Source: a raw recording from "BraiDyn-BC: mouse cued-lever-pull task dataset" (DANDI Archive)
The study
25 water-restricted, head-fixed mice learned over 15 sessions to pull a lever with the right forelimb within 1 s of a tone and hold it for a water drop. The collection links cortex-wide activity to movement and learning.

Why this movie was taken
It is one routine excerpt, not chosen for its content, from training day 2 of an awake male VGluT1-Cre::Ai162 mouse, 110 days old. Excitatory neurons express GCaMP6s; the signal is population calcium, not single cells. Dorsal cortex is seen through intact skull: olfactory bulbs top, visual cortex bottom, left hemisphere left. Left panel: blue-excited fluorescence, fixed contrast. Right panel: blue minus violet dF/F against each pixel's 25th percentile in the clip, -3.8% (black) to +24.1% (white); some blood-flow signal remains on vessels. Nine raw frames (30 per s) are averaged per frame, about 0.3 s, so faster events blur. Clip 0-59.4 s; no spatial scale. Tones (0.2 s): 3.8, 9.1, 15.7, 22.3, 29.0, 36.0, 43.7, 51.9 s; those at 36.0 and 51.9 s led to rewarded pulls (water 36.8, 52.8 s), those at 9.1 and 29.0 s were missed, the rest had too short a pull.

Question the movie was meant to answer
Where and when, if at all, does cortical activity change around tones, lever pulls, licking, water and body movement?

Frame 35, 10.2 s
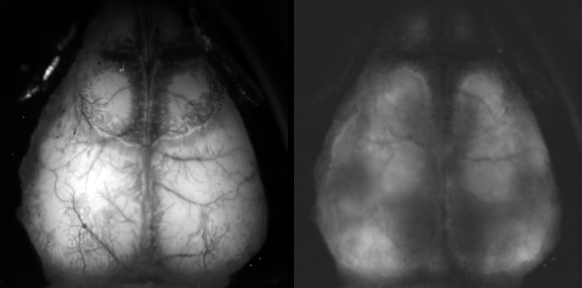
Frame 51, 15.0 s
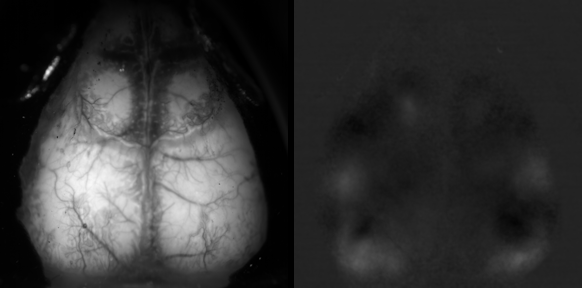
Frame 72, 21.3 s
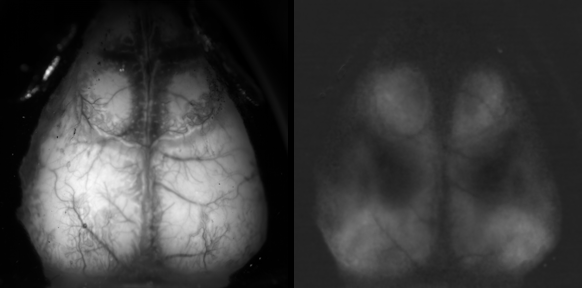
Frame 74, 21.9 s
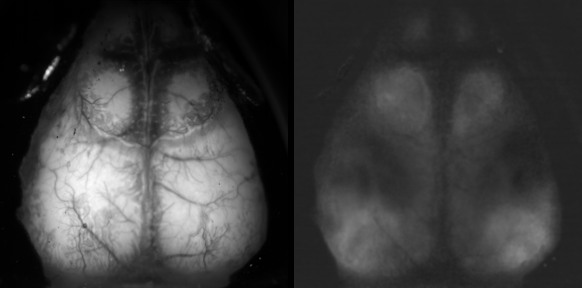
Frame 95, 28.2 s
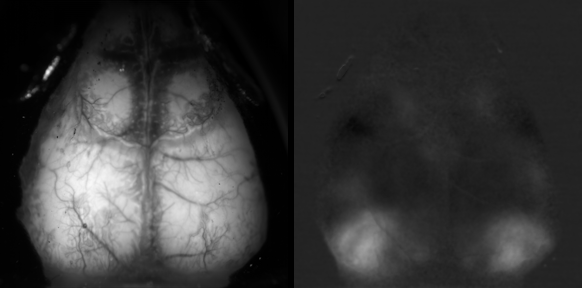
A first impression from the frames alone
High visual-cortex activity just before a tone may go with a slow pull, and suppressed visual cortex with a fast one. From the tone and pull times in the background and notes, the longest delays are 1.5 s (29.0 s tone, after the ceiling-level bilateral burst at 28.5 s), 1.0 s (9.1 s tone, visual foci growing until 9.0 s) and 0.8 s (22.3 s tone, after the 21.6 s burst). The first two were the trials scored as missed. The shortest delay, 0.4 s, followed the 43.7 s tone, when visual cortex on both sides was at the display floor. Both rewarded trials began with left visual cortex low (35.7 and 51.6 s). The 15.7 s tone is an exception: visual cortex was near 7%, but the delay was 0.6 s. The inference is that a posterior-active quiet state delays action, or that both reflect lower arousal. Eight trials cannot establish this, and the notes do not link the bursts to performance.

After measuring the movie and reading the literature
Visual activity before tone and missed pulls: unproven
In three of four missed lever-pull trials (three clips, two mice), visual cortex was brighter just before the tone than on any other trial of that clip, but the link to pull speed is not statistically secure and its cause is untested.

What speaks against the finding comes first. In this clip visual activity just before the tone and pull latency correlate at rho 0.66 in 8 trials (exact p 0.08); removing the 29.0 s or the 43.7 s trial leaves 0.49. In 13 trials from four other clips there is no clear relation (rho 0.21, p 0.50). The decisive tests, whole sessions with pupil and movement, cannot be run here.

What is seen is real. Bilateral posterior bursts peaked at 21.6 and 28.5 s, and both visual cortices were at the display floor before the 43.7 s tone. The uncorrected blue signal gives the same correlation, so blood-flow subtraction did not create it. Two details change: the 15.7 s "exception" came from a frame straddling the tone, and the 9.1 s miss began from an unremarkable 3.0%.

The miss half of the idea fares better than the latency half. In the three clips that contain misses, a missed trial had the highest visual activity of its clip: 3 of 4 misses, two mice, exact within-clip p 0.015. That test was chosen after seeing the data, and one other mouse supplies both additional misses.

What it means is untested. In the main clip the mouse licked 0.3-0.4 s after both missed tones, so it was not unresponsive; in another clip the missed tone drew no lick for 1.8 s, as disengagement would predict. Sensorimotor cortex tracks latency in the main clip as well as visual cortex does (partial rho 0.63 and 0.54), although misses ranked less clearly there (p 0.14). The same mouse on day 14 pulled 0.2 s after a tone that fell at a visual burst. The brightest bursts carry a faint edge ghost that may be a twitch. Pull times are themselves uncertain: long listed pulls were scored as too short, so I infer that brief earlier pulls may be missing.

The nearest opened paper reports slightly lower baseline fluorescence before choices than misses, and faster reactions with weaker slow fluctuations, across cortex (PMC7758730). Another found no effect of visual-area fluctuations on choice or no-go (PMC6510533). A preprint abstract reports that spontaneous cortical phase at cue arrival predicts lever pulling (PMC13738511). The source paper's passages I read do not examine this.

My judgement: chance sampling 38%, engagement state 35%, movement 15%, visual-specific effect 12%. The finding deserves a whole-session test on misses before one on latency.

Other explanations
C. Small movement or eye twitch behind the bursts, competing with the pull (about 15%). FOR: edge ghost in the brightest bursts; movement bins containing the 22.3 and 29.0 s tones are high (1.4, 1.2). AGAINST: those 2 s bins include the post-tone response, and the 36.0 s trial has 1.2 with low V. Untested: no eye or face video, no fast load signal.
D. Visual-specific brake on action, or suppression that speeds it (about 12%). FOR: misses ranked high in V (p 0.015) more clearly than in the sensorimotor ROI (p 0.14; mostly-pre frames 0.006 versus 0.086), and in other5 anterior-mid cortex was at the 18th percentile on the miss. AGAINST: a difference between those p values is not a test of specificity; the same ROI coordinates were used for sensorimotor cortex in every mouse; sensorimotor activity correlates with latency at least as well as V in the main clip; day 14 burst with a 0.2 s pull; PMC6510533 found no effect of visual-area fluctuations on choice or no-go.
E. Time since last pull: rho -0.52, p 0.23 with latency, -0.25 with V. Trial order: rho -0.1. Neither explains it clearly, n is small.
Licking: first-lick delay also correlates with V (rho 0.77, n = 7, only three values), which favours B over a lever-only effect.

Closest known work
Nearest: PMC7758730 (opened). Widefield GCaMP in mice, visual and auditory tasks. Same: mean baseline fluorescence slightly lower before choices than misses; less pre-stimulus low-frequency power with faster reactions, also in the auditory task. Differs: effect global and strongest in somatomotor cortex, main measure 3-6 Hz power, wheel task. Left as new: only the lever-pull setting and single posterior bursts, neither established here.
PMC6510533 (opened): bilateral visual-area fluctuations did not change choice or no-go probability. Opposite result; latency not seen in passages read.
PMC13738511 and PMC13746218 (opened, abstract only): phase of a spontaneous rotational mode in mouse cortex-wide calcium when a cue arrives predicts whether the mouse pulls the lever. Very close in idea; does not name the dataset, visual cortex or latency in its abstract.
PMC5883328 (opened): arousal depolarises then hyperpolarises V1 and hyperpolarises LM; possible mechanism, no such task in passages read.

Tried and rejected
Windows of 0.6, 0.9, 1.2, 2.0 s; hemispheres separately (in 0.6-1.2 s windows left 0.58-0.77, right 0.71-0.76); visual minus the rest (0.58-0.66; 0.18 at 2 s). Post-tone sensorimotor rise as latency: rho 0.45, coarse at 0.3 s. 3 s SD of V: -0.16. Drift: at most 0.045 px. Uncorrected blue signal: same rho. Partial correlation on sensorimotor activity: 0.54 left. Trial order and time since last pull: no clear relation. Positive control: same ROIs recover the bursts and the post-tone sensorimotor rise on every trial. Within-clip rho in clips of 2-4 trials (-1.0, 0.2, 1.0, 0.77) is too sparse to use.
Could processing produce it? Nine-frame averaging smears a burst by up to 0.3 s across a tone and did create the false 15.7 s exception. Clipping compresses extremes and distorts Pearson values; ranks are little affected. The per-clip 25th-percentile baseline prevents comparing absolute levels between clips, hence within-clip ranks. A one-minute excerpt of a 30 min session, with 8 of 99 trials, could produce the trend by selection.

